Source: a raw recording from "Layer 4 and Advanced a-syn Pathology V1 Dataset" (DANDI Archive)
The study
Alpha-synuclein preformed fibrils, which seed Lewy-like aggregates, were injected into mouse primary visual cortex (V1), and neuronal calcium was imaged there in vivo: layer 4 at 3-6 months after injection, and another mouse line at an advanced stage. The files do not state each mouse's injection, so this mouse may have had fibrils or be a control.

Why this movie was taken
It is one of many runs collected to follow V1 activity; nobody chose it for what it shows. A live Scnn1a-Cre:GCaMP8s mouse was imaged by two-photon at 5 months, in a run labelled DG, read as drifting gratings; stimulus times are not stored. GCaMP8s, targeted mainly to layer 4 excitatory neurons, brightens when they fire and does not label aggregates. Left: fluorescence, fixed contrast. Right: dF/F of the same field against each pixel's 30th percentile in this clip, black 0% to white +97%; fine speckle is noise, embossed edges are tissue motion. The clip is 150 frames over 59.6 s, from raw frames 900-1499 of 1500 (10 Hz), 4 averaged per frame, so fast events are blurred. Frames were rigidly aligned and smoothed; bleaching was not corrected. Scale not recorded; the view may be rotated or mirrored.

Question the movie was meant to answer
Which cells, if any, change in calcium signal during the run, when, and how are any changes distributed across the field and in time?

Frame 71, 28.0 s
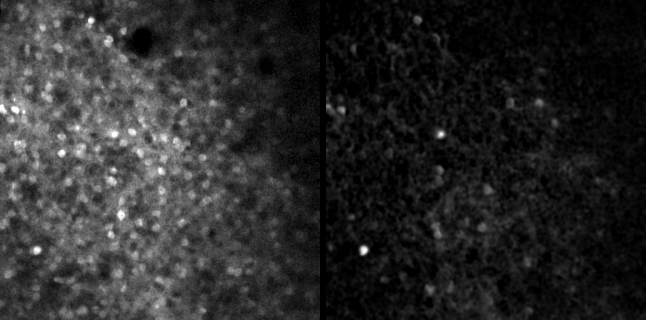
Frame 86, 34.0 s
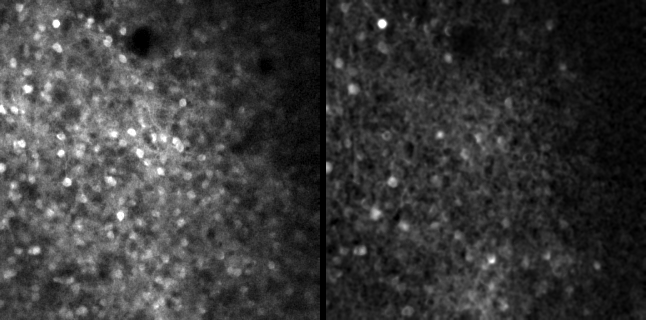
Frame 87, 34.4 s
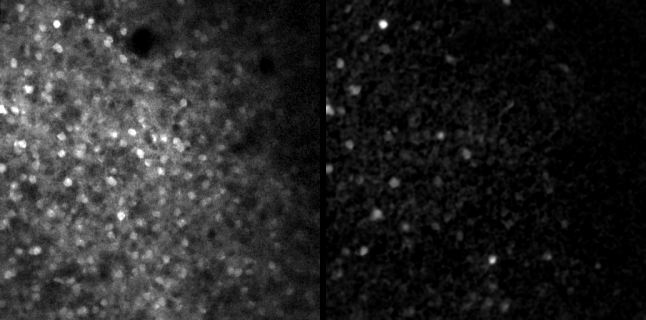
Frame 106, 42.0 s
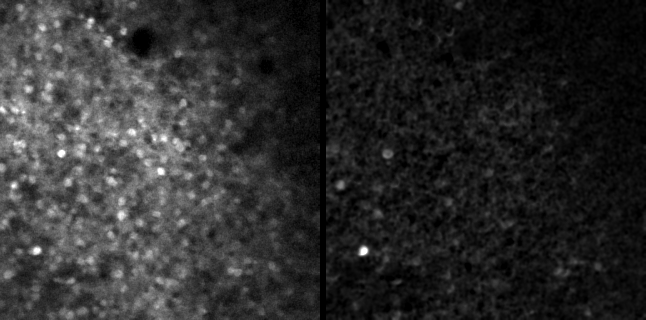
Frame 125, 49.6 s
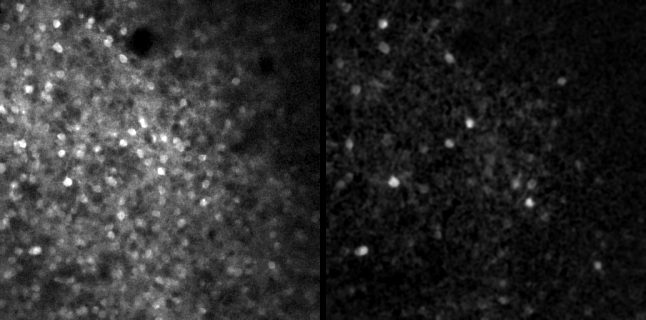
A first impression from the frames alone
The neuron that stays on from about 24 to 32 s appears to be the same one that switches on alone at 42 s, so one cell, perhaps with an adjoining partner, has two plateaus of many seconds. Frames: the compact source at 23.6-34.4 s and the strongest soma of 42.0 s fall at the same close-up position. The notes described them as different events and did not link them. It is faint between the episodes. In both, the signal is sometimes round (25.2, 28.0, 42.0 s) and sometimes widened or two-lobed (27.2, 28.8, 30.4, 44.0, 45.6 s), and a flattened weak signal remains at 54.0 s. Established: GCaMP8s clears within about a second, so each plateau needs renewed spiking. Inference: this is a reproducible mode of one cell or a touching pair, with onsets about 18 s apart. It could be a preferred grating shown again, a strongly coupled or co-tuned pair, or a hyperexcitable cell. The isolated restart at 42 s, when the rest of the field was near its quietest, makes a pure population wave unlikely.

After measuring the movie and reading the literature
One neuron fires in repeated long bouts
One nerve cell in the mouse visual cortex switched on for about 10 seconds, dimmed to about a quarter of its peak, and then switched on again at least twice, while an overlapping second source brightened partly out of step; such repeated bouts are ordinary in these recordings and their cause cannot be tested here.

What cannot be tested comes first: stimulus times, behaviour, injection group and the full 10 Hz run are absent, so the cause of these bouts is open.

The first reader was right that one neuron accounts for both episodes. The right lobe of a dim, elongated body is flat for 20 s, rises at 22-24 s, stays high to about 33 s, falls to roughly a quarter of its height and switches on again within one frame at 42.0 s. Footprints of the two episodes correlate at 0.98, centroids half a pixel apart. A third rise near 50-51 s was missed. Shift and focus do not follow the signal.

Whether there is a partner is less certain. A two-blob fit beats one blob, but no more clearly than in many of 52 isolated cells. The better evidence is temporal: left-edge pixels are low at 24-27 s while the right edge is at its bright level, and from 42-43.6 s to 44-47 s the left rises (439 to 616) as the right falls (802 to 737), with no matching shift. I infer a second overlapping source, probably a neuron. That they touch is not shown in one plane.

The stronger interpretations fail. The left lobe's lag passes a circular-shift test (p = 0.008) but not phase randomisation (p = 0.19). Within-bout correlations are 0.07 and 0.15, and 31% of distant cells match as well. Weak similarity of neighbours is already known (PMC4974656, opened); only this individual example is left as new.

The cell is not exceptional: its longest run ranks 7th and its peak 13th of 105. Two long bouts occur in 7/43 strong cells here, and in 10/146, 4/55, 15/90, 0/8 and, in the spontaneous run, 1/112 elsewhere. Phase-randomised traces produce more, so repeated bouts are not an enriched mode; they are what slow activity looks like in a minute. The low spontaneous count is one animal with a global decline and is no evidence for visual drive.

The 42 s onset is solitary among 105 cells, but the field was at its 58th percentile, not its quietest. A distant cell shares much of the timing (r = 0.78), barely above its null (0.75).

Processing: averaging four frames blurs onsets and limits lag to 0.4 s; clipping (up to 16 px) creates flat tops; rigid alignment leaves at most 0.5 px residual shift. None would create three rises at one fixed soma with steady neighbours. The one-minute excerpt does limit the number of bouts. Falls are slower than typical for the field (half in 1.6-4.4 s v 1.2 s), so slow clearance may lengthen the tails. No source paper was found.

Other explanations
1. Strong private coupling, right leading left: about 5%. The lag correlation is 0.45 with left about 2-3 s later; p = 0.008 against circular shifts but p = 0.19 against phase-randomised traces, so the lead is not established. Also against: zero-lag r 0.20, within-bout r 0.07 and 0.15; 31% of distant cells match as well with lag; pairs under 14 px are no more correlated than pairs at 14-50 px (0.14-0.20 v 0.19).
2. Hyperexcitable or pathology-related cell: about 5%, untestable: injection group unknown, aggregates unlabelled. Longest run ranks 7th and peak 13th of 105, not an outlier.
3. One neuron only, the widening being motion, focus or uneven brightness in one body: about 15%. For: the two-blob shape is not distinctive among 52 controls. Against: opposite changes of the two edges, no matching shift or focus change.
4. Slow calcium clearance or indicator as the full cause: about 5%. Half-falls of 1.6-4.4 s exceed the field median 1.2 s, fitted decays are 2.4-7.3 s, so it may lengthen the tails. It does not explain a roughly 9 s top with renewed peaks.

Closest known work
Nearest opened, PMC4974656 (passages): nearby mouse V1 cells have weakly similar tuning, length constant about 38 um. Same: makes partly similar neighbours expected. Differs: measured tuning in layer 2/3, no multi-second bouts. Left as new: only this individual example.
PMC8643497 (opened passages): two-photon imaging in layer 2/3 somatosensory cortex 9 months after striatal fibrils; raised activity, larger whisking responses and whisking-related correlation, unaltered kinetics of isolated transients. Same: fibril study, cortical calcium. Differs: area, layer, indicator, group statistics; the passages read do not describe repeated bouts or touching pairs.
PMC10060165 (opened passages): jGCaMP8 indicators in V1 layer 2/3 with 2 s gratings. Same: indicator and stimulus class. Differs: no long bouts in the passages read; the in vivo half-decay numbers were not in the text returned.
PMC6971207 (opened passages): layer 4 Scnn1a-Cre V1 cells, GCaMP6f, phase-reversing gratings. Same: cell class. Differs: plasticity of evoked responses.
PMC5078743 (abstract only): weak clustering of orientation preference. PMC8376248 (abstract only): ensembles of coactive V1 cells.

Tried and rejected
Motion and focus as causes of the bouts or widening: no match. NMF separation mixed the lobes, so replaced by a two-Gaussian fit excluding clipped pixels. Two-blob shape as proof of two cells: not distinctive against 52 controls. Right-leads-left lag: p = 0.008 by circular shift but 0.19 by phase randomisation. Two-bout cells as an enriched mode: fewer than in surrogates in every movie. The spontaneous movie as support: 8/113 fell to 1/112 once duplicates and bouts already on at frame 1 were removed. Regular stimulus period: none seen. Same cell in other 1087 movies: layouts differ. "Near its quietest at 42 s": 58th percentile.

